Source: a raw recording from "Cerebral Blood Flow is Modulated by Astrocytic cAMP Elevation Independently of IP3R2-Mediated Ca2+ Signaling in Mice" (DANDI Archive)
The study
The authors ask whether a rise in astrocyte cAMP changes blood-vessel diameter in mouse cortex, and whether that needs calcium release through the IP3 receptor type 2. Astrocytes express bPAC, a bacterial enzyme that makes cAMP under blue light, delivered by AAV.

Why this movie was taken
It is one of many recordings of bPAC and comparison mice; it was not chosen for what it shows and may be uneventful. An awake 10-week-old female C57BL/6j mouse is filmed over somatosensory cortex from above with a one-photon macroscope. A red astrocytic calcium indicator brightens as calcium rises; vessels are dark; single cells are not resolved. Left: fluorescence, fixed contrast. Right: smoothed change from the first 14 s (mid-grey none, white brighter, black dimmer; range ±42.9%). Blue light is on from 14.2 to 15.2 s; the even flash then is light leaking into the camera. The clip is an excerpt, 0 to 89.4 s, 150 frames about 0.6 s apart, each averaging 3 raw frames. Blood volume, movement and bleaching also alter brightness; motion and bleaching are uncorrected. Spatial scale is not recorded; orientation may be rotated or mirrored.

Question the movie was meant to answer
Does the astrocyte calcium signal, or the appearance of the vessels, change after the blue-light pulse, and if so when, where and for how long?

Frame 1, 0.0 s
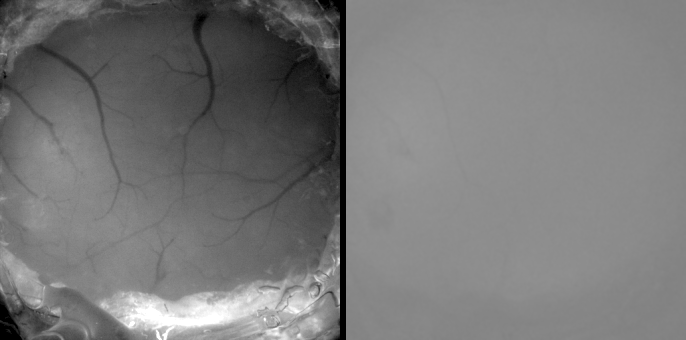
The cortex is seen from above through a window, with astrocytes filling the tissue between branching surface vessels. Astrocytes wrap vessels with endfeet, store calcium in the endoplasmic reticulum, and release much of it through IP3 receptor type 2. In other work, their calcium rises with movement, pupil dilation and noradrenaline [PMC10089924], so an awake mouse may show spontaneous surges. Vessel diameter is set by mural cells, mainly arterial smooth muscle, which astrocytes may influence through released ions, metabolites or lipid messengers. The vessels look dark because haemoglobin absorbs light; this view alone does not securely separate arteries from veins.

The experiment will make bPAC raise astrocyte cAMP for a moment, asking whether calcium and vessel calibre follow. cAMP itself is not imaged, and the calcium signal pools many cells.

The astrocyte network is not quite at its reference level: the signal starts about 5% above it, roughly 6% where the indicator is brightest, 3% on the far side and less over bone. A small, tissue-wide calcium surge may be under way, or there may be less blood over the tissue. Two darker patches on the brightest side share less of this offset, and the vessel traces are faintly dark. The brighter resting signal there could be denser viral expression or uneven illumination, so it does not imply higher calcium. The large trunks and fine branches are sharply outlined, giving a reference for later calibre.

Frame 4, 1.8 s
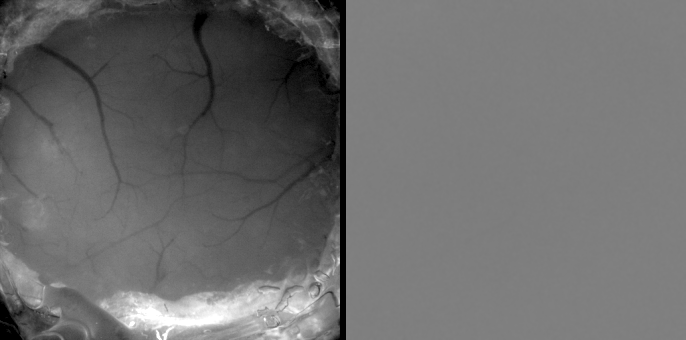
The astrocyte network finishes coming down from a small tissue-wide elevation during these two seconds, still long before the blue light, so bPAC cannot be involved. The signal falls across the cortex from about 5% above the reference to slightly below it, fastest at first and then more slowly.

This is probably the tail of a physiological event. The clip is an excerpt from the middle of a longer recording, so a lamp settling at switch-on is not expected, and a loss of some 5% in 1.8 s that then stops is too abrupt for bleaching. A diffuse calcium surge, such as noradrenaline can trigger in awake mice, would fall together like this, most where the indicator is brightest and less over bone. Blood refilling the tissue could contribute.

The faintly dark vessel traces and the two darker patches fade along with the offset. The large trunks and their branches keep the same visible calibre, so vascular tone shows no obvious shift.

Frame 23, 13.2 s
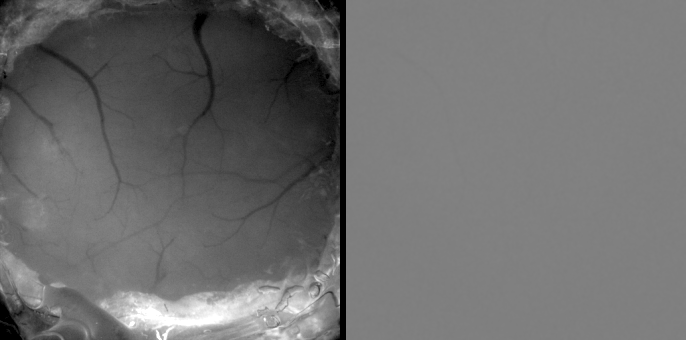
The astrocyte network stays at rest through most of this pre-light period. The indicator holds about 1% below the reference until 10.2 s, then brightens across the whole cortex to about 3% above it at 12.0 s, and by 13.2 s has nearly returned. With the blue light still to come, bPAC cannot be the cause.

The rise has no origin or spreading front. The large vessels turn faintly pale at 11.4 s, just before the tissue crest, then faintly dark as the tissue dims. The brain does not shift sideways or lose focus measurably, so a brief loss and return of blood, which first uncovers and then absorbs fluorescence, probably contributes more than movement. In other work, constriction and dilation change even calcium-insensitive fluorescence in this way [PMC12119086]. A weak arousal-driven calcium rise may accompany it, since the two patches on the brightest side gain less than their neighbours.

The trunks appear roughly 2% narrower during this event, close to the limit of what can be measured here. Any response to the light must therefore exceed or outlast these brief, few-percent fluctuations.

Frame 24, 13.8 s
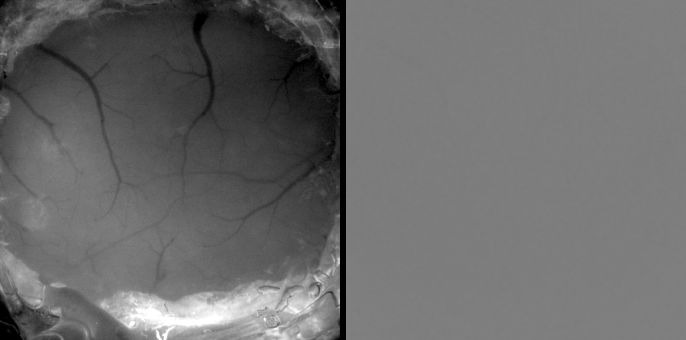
The astrocyte network has finished returning to rest just before the blue light, with no visible calcium event in this interval. The indicator slips by about a percent everywhere at once, to just below the reference level where it lay before the rise at 12.0 s, and only very faint dark vessel traces remain. That fits blood refilling the tissue, though a weak, diffuse calcium decline would look much the same at this size.

The trunks and fine branches keep their calibre within a couple of percent, so arterial smooth muscle shows no obvious change in tone. No flash is visible yet, so bPAC has presumably not been driven, and any cAMP in these astrocytes should reflect their own resting production plus whatever dark activity the enzyme has, which is low but not zero in other cells [PMC8522238]. This is a clean starting point for judging the response.

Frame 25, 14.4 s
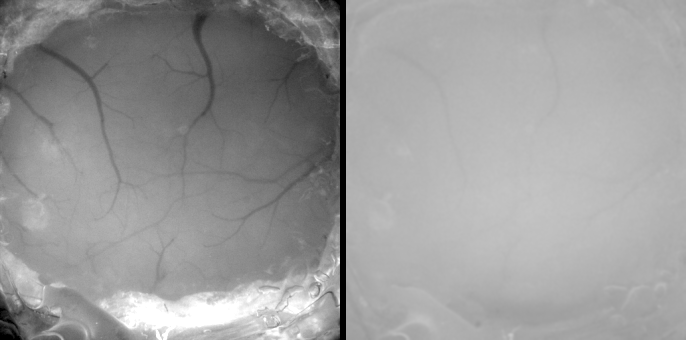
The blue light is now reaching the cortex, so bPAC in the astrocytes should be switching on: its flavin-binding domain absorbs the light and its cyclase domain begins turning ATP into cAMP. None of this is imaged. The jump of roughly 20% across the cortex within one frame also extends onto the bone and window rim, where there are no cortical astrocytes. That fits blue light leaking into the camera, so it is not evidence of calcium release, and any true calcium change is masked for now.

The vessels appear as faint dark lines in the change map because they brighten proportionally less than the tissue, probably because haemoglobin absorbs much of the added light. Their trunks and branches keep the same visible calibre, so this is not evidence of dilation. In other work, bPAC stays active for seconds after its light ends, so cAMP could keep rising after the pulse, when the astrocyte signal becomes readable again.

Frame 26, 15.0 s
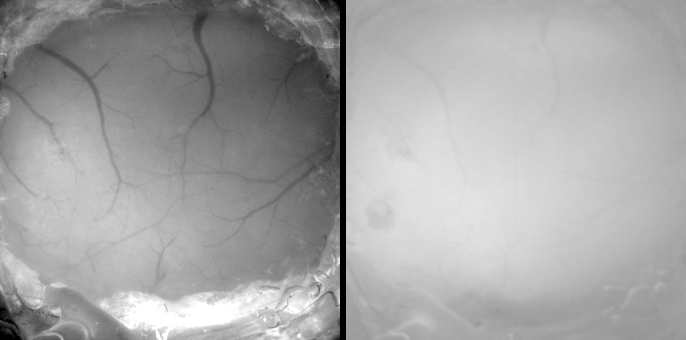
The astrocyte tissue, still under blue light, should be building up cAMP through bPAC, and the cortex now adds something that leaked light does not explain. Its change rises from about 19% to 25% overall, and above 30% on the side where the indicator is brightest, but by only a percent or two on the far side. Bone barely gains and the outer edge of the field dims slightly, so the leak is not growing. Simple scaling of the leak would also keep its pattern, yet two small patches on the brightest side switch from slightly above their surroundings to clearly below them.

The surrounding tissue has therefore probably begun to brighten, with the patches lagging, perhaps because they hold less indicator or bPAC, or are damaged tissue. Early calcium release is possible, and in neurons a brief flash on bPAC raises cAMP to its peak within about 1.2 s [PMC8522238], fast enough to lead it. Direct excitation is also possible: some red calcium indicators brighten under blue light without any calcium change, though others do not [PMC4846379]. A brightening that outlasts the light would favour calcium.

The trunks and branches keep their calibre, so smooth muscle shows no visible response.

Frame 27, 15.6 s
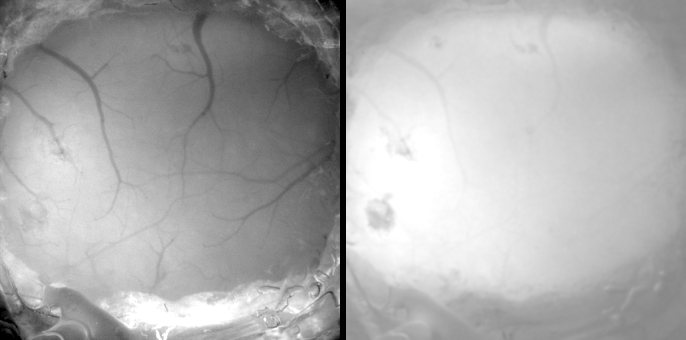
The astrocyte network now appears to be raising its calcium across most of the exposed cortex, a little over a second after bPAC was first driven. The blue light should have ended at 15.2 s, yet the cortex brightens further while bone hardly changes and the outermost edge of the field loses much of its leak, so leak cannot explain the rise. It is strongest on the side with the brightest resting indicator, where the map reaches its ceiling of about 43% and hides the true value, against about 20% on the far side. What glow remains over bone and rim is probably mostly fluorescence scattered from the cortex.

The cAMP may be promoting calcium release from the endoplasmic reticulum, perhaps through IP3 receptors. In cultured astrocytes, a light-driven receptor coupled to cAMP also raises calcium, probably through Epac and phospholipase C, with released ATP amplifying it [PMC4169180]. Light-induced brightening of the red indicator could also outlast a pulse.

The two lagging patches sharpen into ragged islands, and smaller ones appear near a large trunk. They probably contain fewer responsive astrocytes or less indicator, although local blood could also mute them. Trunks and branches keep their visible calibre, so any calcium rise precedes an obvious vascular response.

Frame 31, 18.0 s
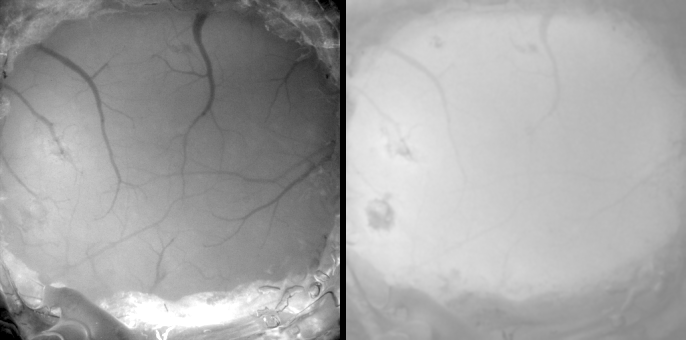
The astrocyte network reaches its calcium peak at about 16.2 s and is already coming down. The indicator climbs once more roughly a second after the light ended, by about 5% on the far side where the map is not clipped; leaked light cannot do this and a relaxing optical effect on the indicator would not be expected to, so a real calcium rise is now better supported. The ceiling hides the peak height around the two lagging islands. The signal then falls across the whole cortex together, with no front, leaving about 18-33% above baseline at 18.0 s.

If bPAC is still making cAMP, as its slow shut-off elsewhere suggests, the fall probably reflects calcium pumped back into stores and release channels closing. A startle-driven noradrenaline surge could produce a similar widespread transient.

The islands keep their positions, although the margins of the one on the vessel brighten and then dim with their neighbours, so those edges share the response. The vessels keep darkening against the tissue until 17.4 s, about a second after the tissue has begun to dim, and only then fade. That lag fits a little more blood absorbing light, so part of the early dimming may be vascular. The trunks do not measurably widen, so dilation of these large vessels is not shown.

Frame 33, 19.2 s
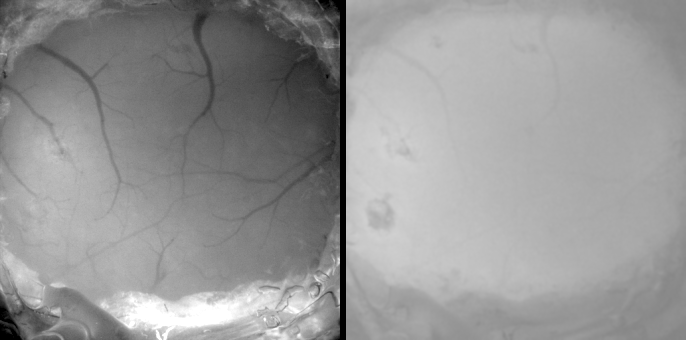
The astrocyte network keeps clearing its calcium four seconds after the blue light ended. The indicator falls by roughly a quarter of its remaining rise in 1.2 s, to about 13-25% above baseline, everywhere at once. The side with the brightest resting indicator stays highest, perhaps because its astrocytes carry more bPAC or indicator and so responded more strongly. Pumps are probably returning calcium to the endoplasmic reticulum and out of the cell, though the indicator's own unbinding slows what we see.

The islands fade because their surroundings dim more than they do, which fits tissue that took little part in the response. The rim dims too, so much of its late glow was probably scattered cortical fluorescence.

The dark vessel traces lose nearly half their strength, proportionally more than the tissue, so any extra blood in the trunks is already draining. No dark borders appear beside them and their width does not increase, so dilation of these trunks is not driving the dimming, although blood volume in smaller vessels could add to it.

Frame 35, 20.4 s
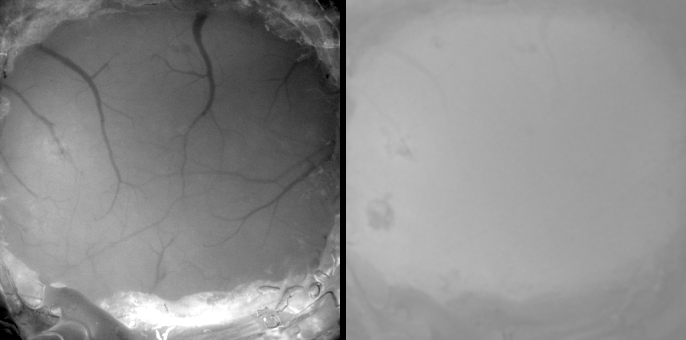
The astrocyte network is still unloading calcium five seconds after the light, with no second surge. The indicator drops in both 0.6 s steps, to roughly 10-20% above baseline, losing perhaps a quarter to a third of its remaining rise. That is close to the proportion lost in the previous interval, as expected if pumps clear calcium in proportion to what is left, though indicator unbinding would give a similar curve. If bPAC is still making cAMP, that cAMP is not holding calcium at its peak.

The cortex dims together, and the side with the brightest resting indicator remains highest, so the gradient follows the size of the response rather than a travelling wave. The two islands keep their outlines but lose contrast as their neighbours decline, again fitting weakly responding tissue.

The vessel traces have almost gone without dark edges forming beside them, and the trunks keep their calibre. Smooth muscle therefore shows no visible dilation or constriction, although small changes could go unseen at this scale.

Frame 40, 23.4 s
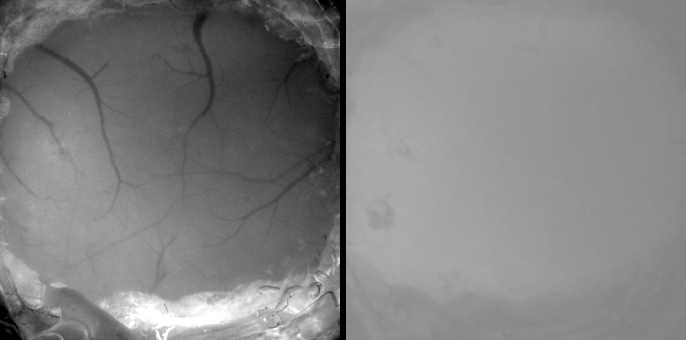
The astrocyte network keeps clearing its calcium, now eight seconds after the blue light, but less steadily than before. The indicator halts at about 13% above baseline from 20.4 to 21.6 s, then falls again across the whole cortex to about 9%, or 5-13% from the far side to the brightest. Losing only a third of the remaining rise in three seconds is clearly slower than the quarter lost every 1.2 s earlier. A brief renewed calcium release, or a little less blood over the tissue, may have offset the pumps during the halt. A slow tail is possible if cAMP still favours some release, but bleaching and blood volume make that hard to judge.

The side with the brightest resting indicator remains highest, and the two islands fade in place as their neighbours dim, which again fits a weak response there.

The large trunks and their branches keep their visible calibre. Their dark traces almost vanish during the halt and return slightly as the fall resumes, which points to small changes in blood rather than smooth muscle relaxing for long; a lasting vascular response is still not evident.

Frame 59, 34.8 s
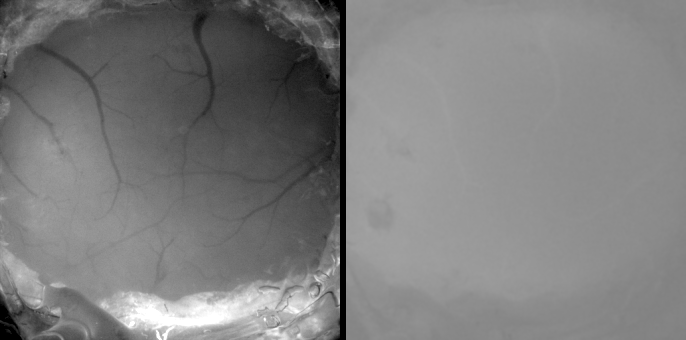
The astrocyte signal stops falling and begins to swing, up to about twenty seconds after the blue light. It bottoms near 8% above baseline at 24.6 s, builds to about 11% at 29.4 s, drops to 6%, returns to 11% at 32.4 s, sinks to 5% at 34.2 s and is rising again at 34.8 s. The whole cortex moves together, so the steady clearance after the peak has given way to repeated tissue-wide fluctuations on a raised level.

The raised level keeps the peak's pattern, highest where resting indicator is brightest, and the two islands keep their outlines, so it is probably a remnant of the same response. Lingering cAMP may sustain some calcium release or entry against the pumps; in neurons, cAMP made by bPAC in a brief flash halves in about 10 s [PMC8522238]. Lasting light-induced brightening of the red indicator could look similar.

The quick swings, about three seconds apart, probably owe much to blood. The large trunks turn dark as the tissue drops at 30.6 and 33.6 s and pale as it brightens at 32.4 and 34.8 s, without any measurable shift or focus change. Less blood would uncover fluorescence and more would absorb it. The trunks show no lasting calibre change.

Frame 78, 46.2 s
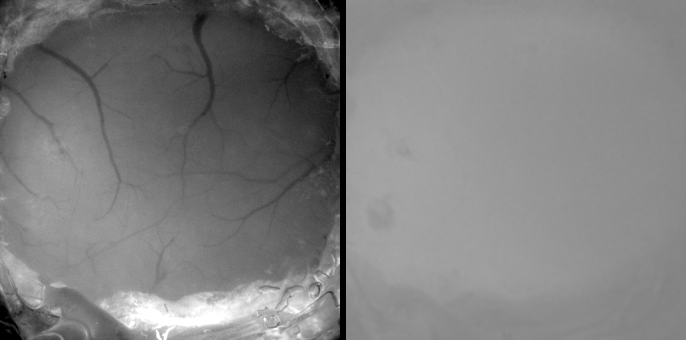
The cortex goes through slower, tissue-wide swings that probably mix astrocyte calcium with blood volume. The indicator climbs to roughly 8-15% above baseline at 36.6 s, sinks to about 1-6% by 42.6 s with a small shoulder at 40.8 s, then recovers to a second crest of 5-13% at 45.6 s and is slipping again at 46.2 s, thirty-one seconds after the light. The whole cortex changes together, while bone and rim change less, so a lamp fluctuation alone is unlikely.

The two islands stand out at each crest and fade at the trough, so the tissue repeats part of the spatial pattern of the first response. Residual cAMP could favour renewed release from stores, but arousal-driven noradrenaline could cause similar swings in an awake mouse.

The large trunks turn pale at 35.4 and 45.0 s, about a second before each crest, and lose the trace as the tissue dims. A calcium rise alone should leave vessels relatively darker, as after the pulse, so less blood probably helps to start these swings. The brain does not measurably move. The trunks look about 4% narrower around 37 s and regain their width by 44 s, so a brief, slight constriction is possible.

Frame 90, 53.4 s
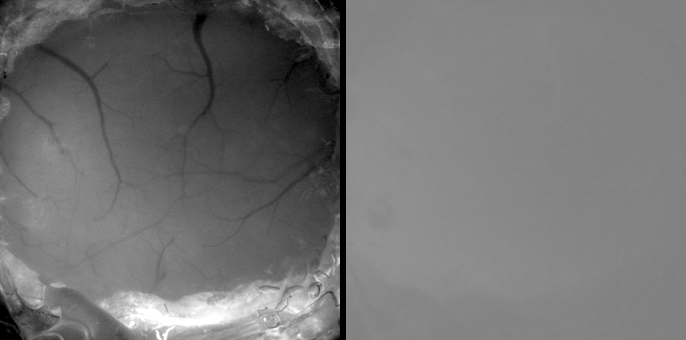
The astrocyte network makes another slow, tissue-wide swing and ends nearer rest, about thirty-eight seconds after the blue light. The indicator halves to about 4% above baseline by 47.4 s, recovers to roughly 5-11% at 50.4-51.0 s, then falls across the whole cortex to about 1-5% at 53.4 s. This is the lowest level since the pulse, so any lingering cAMP is not holding calcium steadily high. Repeated release and re-uptake, perhaps paced by arousal, could produce these swings, but blood volume probably contributes.

The two islands keep contrast through the recovery and fade at the trough, again fitting tissue that takes little part in the response.

The large trunks darken briefly at 46.8 s, as the tissue drops fastest, and turn pale at 48.0 s before it recovers, as expected if blood first fills and then leaves the cortex. Their pale traces survive the final dimming, so they do not simply follow the tissue signal. The brain shows no sideways shift that would explain them. The trunks appear 3-4% narrower around 50 s, but that is near the measuring limit and accompanies changing brightness, so constriction remains unproven.

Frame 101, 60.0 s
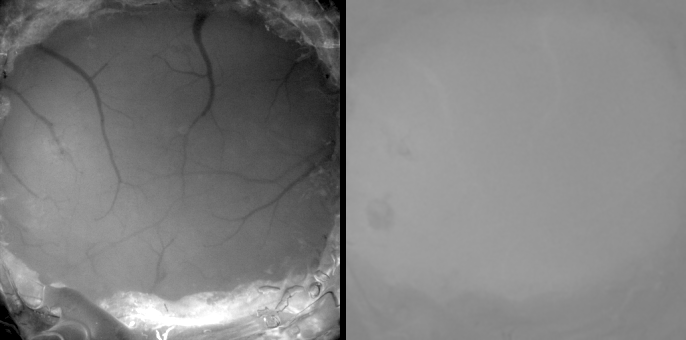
The astrocyte network probably starts another slow calcium rise, more than forty seconds after the blue light. The indicator lingers near rest, about 1.5% up, until 55.8 s, turns upward at 56.4 s, climbs to 6% by 58.2 s, pauses, and reaches roughly 6-11% above baseline at 60.0 s. The whole cortex rises together with no visible front, while bone and rim change less, so a lamp fluctuation alone fits poorly.

The two islands regain sharp, ragged outlines as their neighbours brighten, so the same tissue again responds weakly. The rise is nearly as large on the far side as on the brightest side, unlike the light response, so it does not simply repeat that event. Stores that refilled during the trough may be releasing calcium again. Arousal-driven noradrenaline fits so late a rebound at least as well as lingering cAMP, and without a longer pre-light record the two cannot be separated.

Pale traces on the large trunks are clearest at 57.6-58.2 s, then weaken slightly while the tissue stays bright, so a brief loss of blood probably helps the first part of the rise. The trunks appear about 3-4% narrower by 59.4-60.0 s, most in one of them. That hints at slight constriction without proving it.

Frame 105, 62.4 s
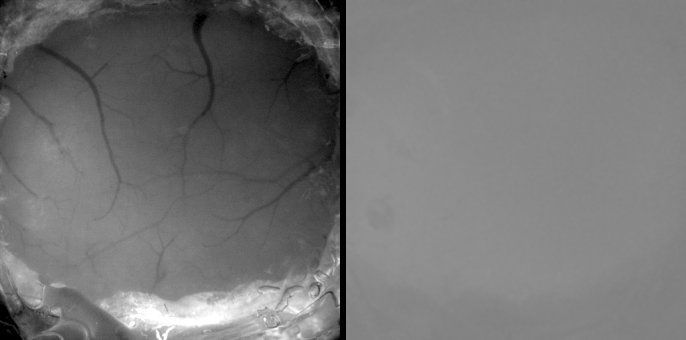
The astrocyte network is probably coming down from its latest slow calcium rise, forty-seven seconds after the blue light. The indicator crests at 60.6 s, at about 7-11% above baseline, then drops across the whole cortex to about 2-5%, with no travelling front. Each step is larger than the last, unlike the front-loaded decay after the first peak. Release may therefore have tapered off before pumps took over, although a gradual increase in blood volume could also darken the tissue this way.

This crest comes about ten seconds after the one near 51 s, and earlier gaps were as short as three, so the swings are irregular. That fits fluctuating arousal and blood volume better than a single, slowly fading cAMP signal, but does not exclude cAMP.

The island on the vessel almost disappears and the larger one pales, as their neighbours lose signal. The large trunks keep faint pale traces while the tissue dims. They look narrowest at the crest, by about 4-5% on average, and partly recover by 62.4 s, so a brief, slight constriction is possible but close to the measuring limit.

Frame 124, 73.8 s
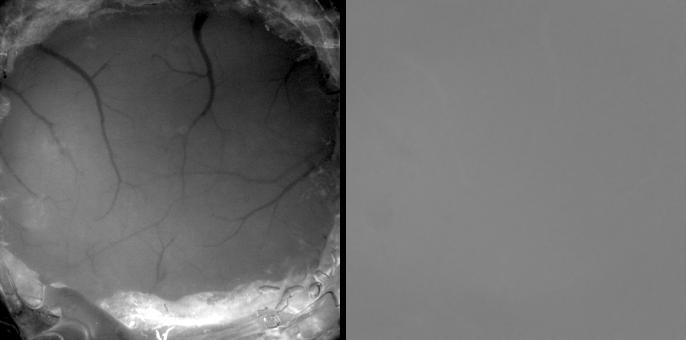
The astrocyte network finishes its descent and stays close to rest, almost a minute after the blue light. The indicator falls slightly below baseline by 64.8 s, then wavers between about -1% and +1.5% to 73.8 s, with small bumps at 66.6, 68.4 and 73.2 s; the side with the brightest resting indicator stays some 2-4% above the far side. These movements are no larger than those before the light, so they need no lingering cAMP effect, and no swing like those cresting near 51 and 60 s follows. Calcium release and clearance are probably near balance, though bleaching could hide a small remaining elevation.

The larger island is only faintly darker than its neighbours at 66-68 s, as expected when the surrounding tissue is barely active.

Pale traces appear along several large trunks at 66.0 s, while tissue signal is low, and mostly fade by 70.2 s. These trunks run in different directions and the image neither shifts nor loses focus, so less blood in them explains this better than movement. Similar traces preceded the light, and calibre is within about 2% of its starting value, so a bPAC-driven vascular response remains unproven.

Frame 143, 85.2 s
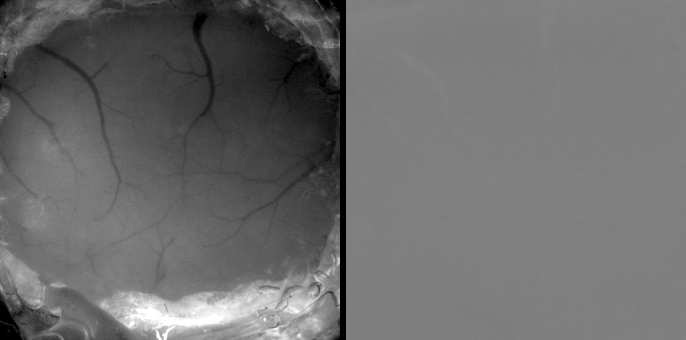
The astrocyte network probably makes one more tissue-wide calcium rise, so the quiet state in my last note was only a pause. The indicator climbs from just below baseline at 75.0 s to about 6-7% at 78.6 s, sixty-four seconds after the blue light, passes below baseline at 82.2 s, makes a small bump of under 2% at 84.0-84.6 s and is back at baseline at 85.2 s. Bone and rim change less, and the two islands reappear with the larger rise and fade with the fall. Yet this time the far side gains more than the side with the brightest indicator, the reverse of the light response. Arousal-driven release and changing blood volume fit so late and different a surge better than lingering cAMP.

The large trunks turn pale just before and during the rise, most at 78.0 s, and again at 83.4-84.0 s with the tissue near rest, fading by 85.2 s. The image does not measurably shift or blur, so brief loss of blood is more likely than movement or focus, and probably adds to both rises. The trunks look about 4% narrower at 77 s but within 1-2% of their starting width at 84 s, so calibre shows no lasting change.

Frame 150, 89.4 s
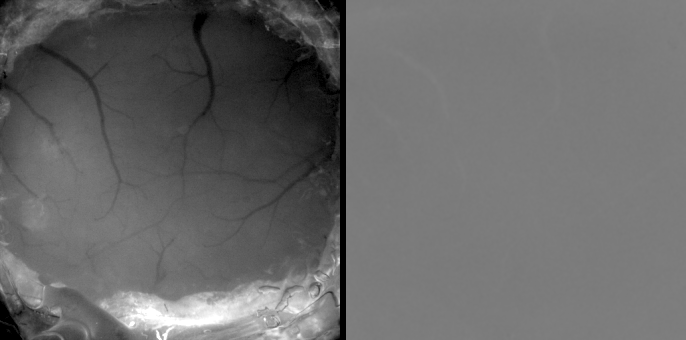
The astrocyte network ends the clip at rest, seventy-four seconds after the blue light, with no further calcium rise. The indicator slips across the whole cortex to about 2-3% below baseline by 86.4 s, then creeps back to about 1.5% below. Bleaching may contribute to this low level, but it cannot explain a step within about a second that partly reverses, so a little more blood volume or a small fall in calcium probably adds to it. The two islands stay invisible, as expected when their neighbours are inactive.

Pale traces on several trunks strengthen around 87.6-88.8 s and weaken slightly by 89.4 s, as the tissue slowly recovers. That argues against more blood in these trunks, but similar traces preceded the light, and calibre is within about 2% of its starting value.

Overall, the movie supports a widespread calcium rise peaking within about two seconds of light onset, falling mostly over the next eight, then irregular swings in which blood volume probably takes part. A light-driven vascular response is not established.

